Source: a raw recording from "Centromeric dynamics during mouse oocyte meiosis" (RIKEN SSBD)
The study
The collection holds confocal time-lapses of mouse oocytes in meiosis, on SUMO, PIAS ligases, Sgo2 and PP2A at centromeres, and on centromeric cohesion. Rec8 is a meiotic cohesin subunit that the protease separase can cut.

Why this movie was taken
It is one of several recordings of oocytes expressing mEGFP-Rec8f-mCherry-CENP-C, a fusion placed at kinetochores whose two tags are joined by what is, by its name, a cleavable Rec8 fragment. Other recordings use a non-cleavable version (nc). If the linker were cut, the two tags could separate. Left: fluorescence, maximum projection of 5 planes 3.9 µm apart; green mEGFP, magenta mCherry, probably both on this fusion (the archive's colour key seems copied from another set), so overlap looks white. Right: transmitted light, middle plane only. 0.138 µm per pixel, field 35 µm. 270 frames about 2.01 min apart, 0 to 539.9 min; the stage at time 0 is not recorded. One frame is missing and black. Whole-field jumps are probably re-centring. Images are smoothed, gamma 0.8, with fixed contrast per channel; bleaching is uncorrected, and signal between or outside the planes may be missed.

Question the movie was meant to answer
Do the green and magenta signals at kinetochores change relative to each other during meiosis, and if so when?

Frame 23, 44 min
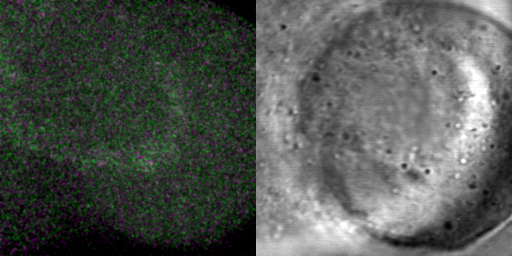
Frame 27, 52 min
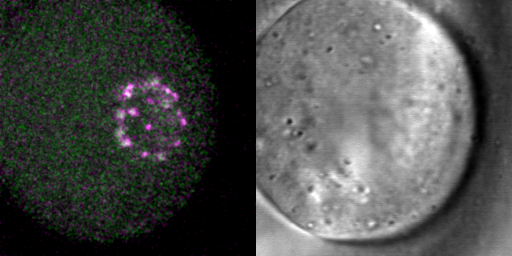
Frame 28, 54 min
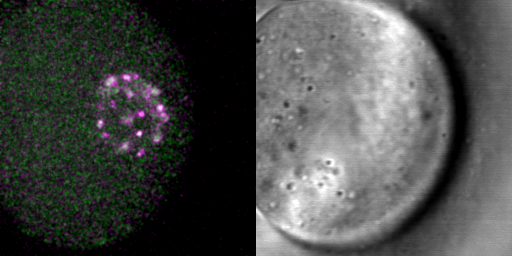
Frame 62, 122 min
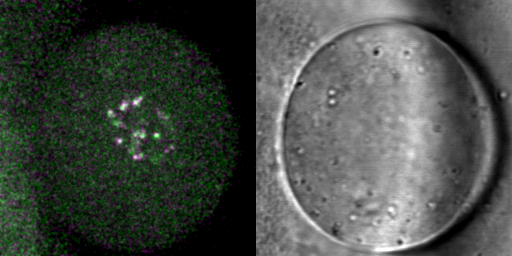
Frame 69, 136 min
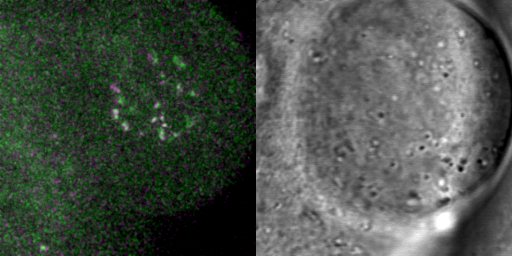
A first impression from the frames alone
The cleavage signal resets: mEGFP returns to kinetochores within about an hour of its minimum. Frames: the ratio climbs from about half at 54 min to 0.6 at 76 min and near its start by 108-112 min. Kinetochore mEGFP itself rises by roughly half by 72-80 min while mCherry stays high, which mCherry bleaching cannot produce. Two other cleavable-linker oocytes recover too, and non-cleavable ones show little drift. Inference: intact fusion loads while separase is off, so the reporter can be reused and its recovery could time separase shut-off. Loading also seems possible in the polar body after division.

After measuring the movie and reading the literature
Cut kinetochore reporter regains its colour balance
In all three mouse eggs that divided while carrying the cuttable two-colour tag, the tag lost green relative to magenta when the chromosomes separated and regained its starting colour balance about 70 to 90 minutes after the low point, partly because green rose and largely because magenta fell, with the cause untested.

Cause first: no bleaching, translation block or full stack is available, so reloading of the reporter is inferred, not shown.

The reporter joins green mEGFP to mCherry-CENP-C through a Rec8 piece, so separase cutting should leave kinetochores magenta. In the main movie the green/magenta ratio is steady at 1.05 until the sets separate at 28 min, then falls to 0.52 of its start by 48 min. It then recovers with a half-time of 33 min (28-38), reaching 0.9 after 62 and 1.0 after 86 min. All three dividing cleavable oocytes opened behave this way (half-times 29-33 min, minima 0.31-0.52). One cleavable oocyte without visible anaphase and two non-cleavable oocytes show no comparable dip.

The title 'mEGFP returns' is too strong. In the main movie green rises 25%, not half, and magenta stays high for only about 30 min. Absolute green settles at about 40-60% of its pre-anaphase level in all three, and integrated green falls again in two of three. In the main movie the egg set reaches 0.94, the polar-body set 1.07. What recovers is the ratio.

Could the data handling produce it? Non-cleavable ratios drift 10-25% over 6-9 h, too little for bleaching or FRET relief to explain a 2-3 fold change, and their chromosomes clump and disperse without a dip. At matched magenta, green still rises 40 to 60. But five projected planes 3.9 µm apart, display clipping of 2-3% of magenta pixels during the dip, and re-centring that may switch the set followed (160210_L12) limit absolute values. Different spot selections change the depth of the dip and the plateau.

If green measures intact fusion, the green-less magenta share falls to nearly nothing within 80 min in all three, while the intact share gains clearly in one (26 to 46), modestly in one (38 to 46), and transiently in one. Exchange of cut for intact protein fits best (about 65%). Selective destruction of the cut half or rebinding of freed green is not excluded. The curve does not time separase shut-off.

Sensor-based evidence that separase is inactivated again on entry into meiosis II is known (PMC9656630), and cyclin B1 is needed for it (PMC12436617). CENP-C was immobile in mitotic chicken cells (PMC8942963), so fast loss of the cut half would be of some interest. The parent paper could not be read; these files carry its Figure S4A name. What remains is a repeatable property of the reporter and a modest lead about CENP-C turnover.

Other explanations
1. mCherry bleaching alone (5%): non-cleavable ratios drift 10-25% over 6-9 h, about 10% in the first 90 min, against 2-3 fold here; green itself also rises. It can explain the last 10% of recovery and some overshoot.
2. Depth, focus, clump packing (10%): 2 of 2 non-cleavable oocytes clump and disperse more than two-fold with ratio near 1; pre-anaphase ratio varies little with brightness (1.00-1.08 in main); the rise holds at matched mCherry. But 5 sparse projected planes cannot exclude a share, especially for the absolute rise in green.
3. FRET relief as mCherry fades (3%): no matching rise in non-cleavable oocytes.
4. Freed mEGFP-Rec8 fragment rebinding (7%): not tested; would not by itself explain loss of the green-less mCherry share.
5. Active destruction of the cut mCherry-CENP-C half (10%), with or without loading of intact fusion: not tested. It fits the large fall of the green-less share. My recollection that the C-terminal Rec8 fragment is an N-end-rule substrate was not found in open literature.

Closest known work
Nearest opened: PMC9656630 (passages read). It states that an Scc1 separase sensor in live mouse oocytes shows separase active in metaphase I, then inactivated again as oocytes enter meiosis II (citing Nikalayevich 2018, not open to me). Same: on-then-off separase activity followed by sensor. Left as new: the time course and channel split of recovery for a Rec8 piece on CENP-C at kinetochores, unless the unread papers give it.
PMC12017502 (passages read): H2B-based Scc1 and Rec8 sensors in mouse oocytes, ratio profiles with a cleavage minimum. Same readout; chromatin instead of kinetochore; recovery not discussed in passages read, figure not seen.
PMC12436617 (passages read): cyclin B1 re-inhibits separase after anaphase I; no sensor reloading in passages read.
PMC8942963 (passages read): CENP-C mobile in interphase, immobile in mitosis (chicken DT40 FRAP).
PMC4191886 (passages read): centrosomal separase sensors, stably bound by FRAP.
PMC10721191 (search abstract only, not opened): dynamic CENP-C in Drosophila oocyte prophase.

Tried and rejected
Brightest-mCherry spot selection understates recovery because noise is selected in the denominator. Spot measures selected on both channels give the same direction in all three dividing oocytes, but main frames 31-48 are noisy (IQR about 0.6-2.3) and the dip is shallower. 160210_L12 frames where chromosomes leave the planes (about 41-49) gave spurious ratios above 1.3 and were excluded by requiring green-red pixel correlation above 0.5. Bleaching and clump geometry were tested on two non-cleavable movies and rejected as the main cause. Recovery as a clock for separase shut-off was rejected as confounded. The title's 'mEGFP returns' was narrowed to recovery of the ratio, because absolute green does not return to its starting level.

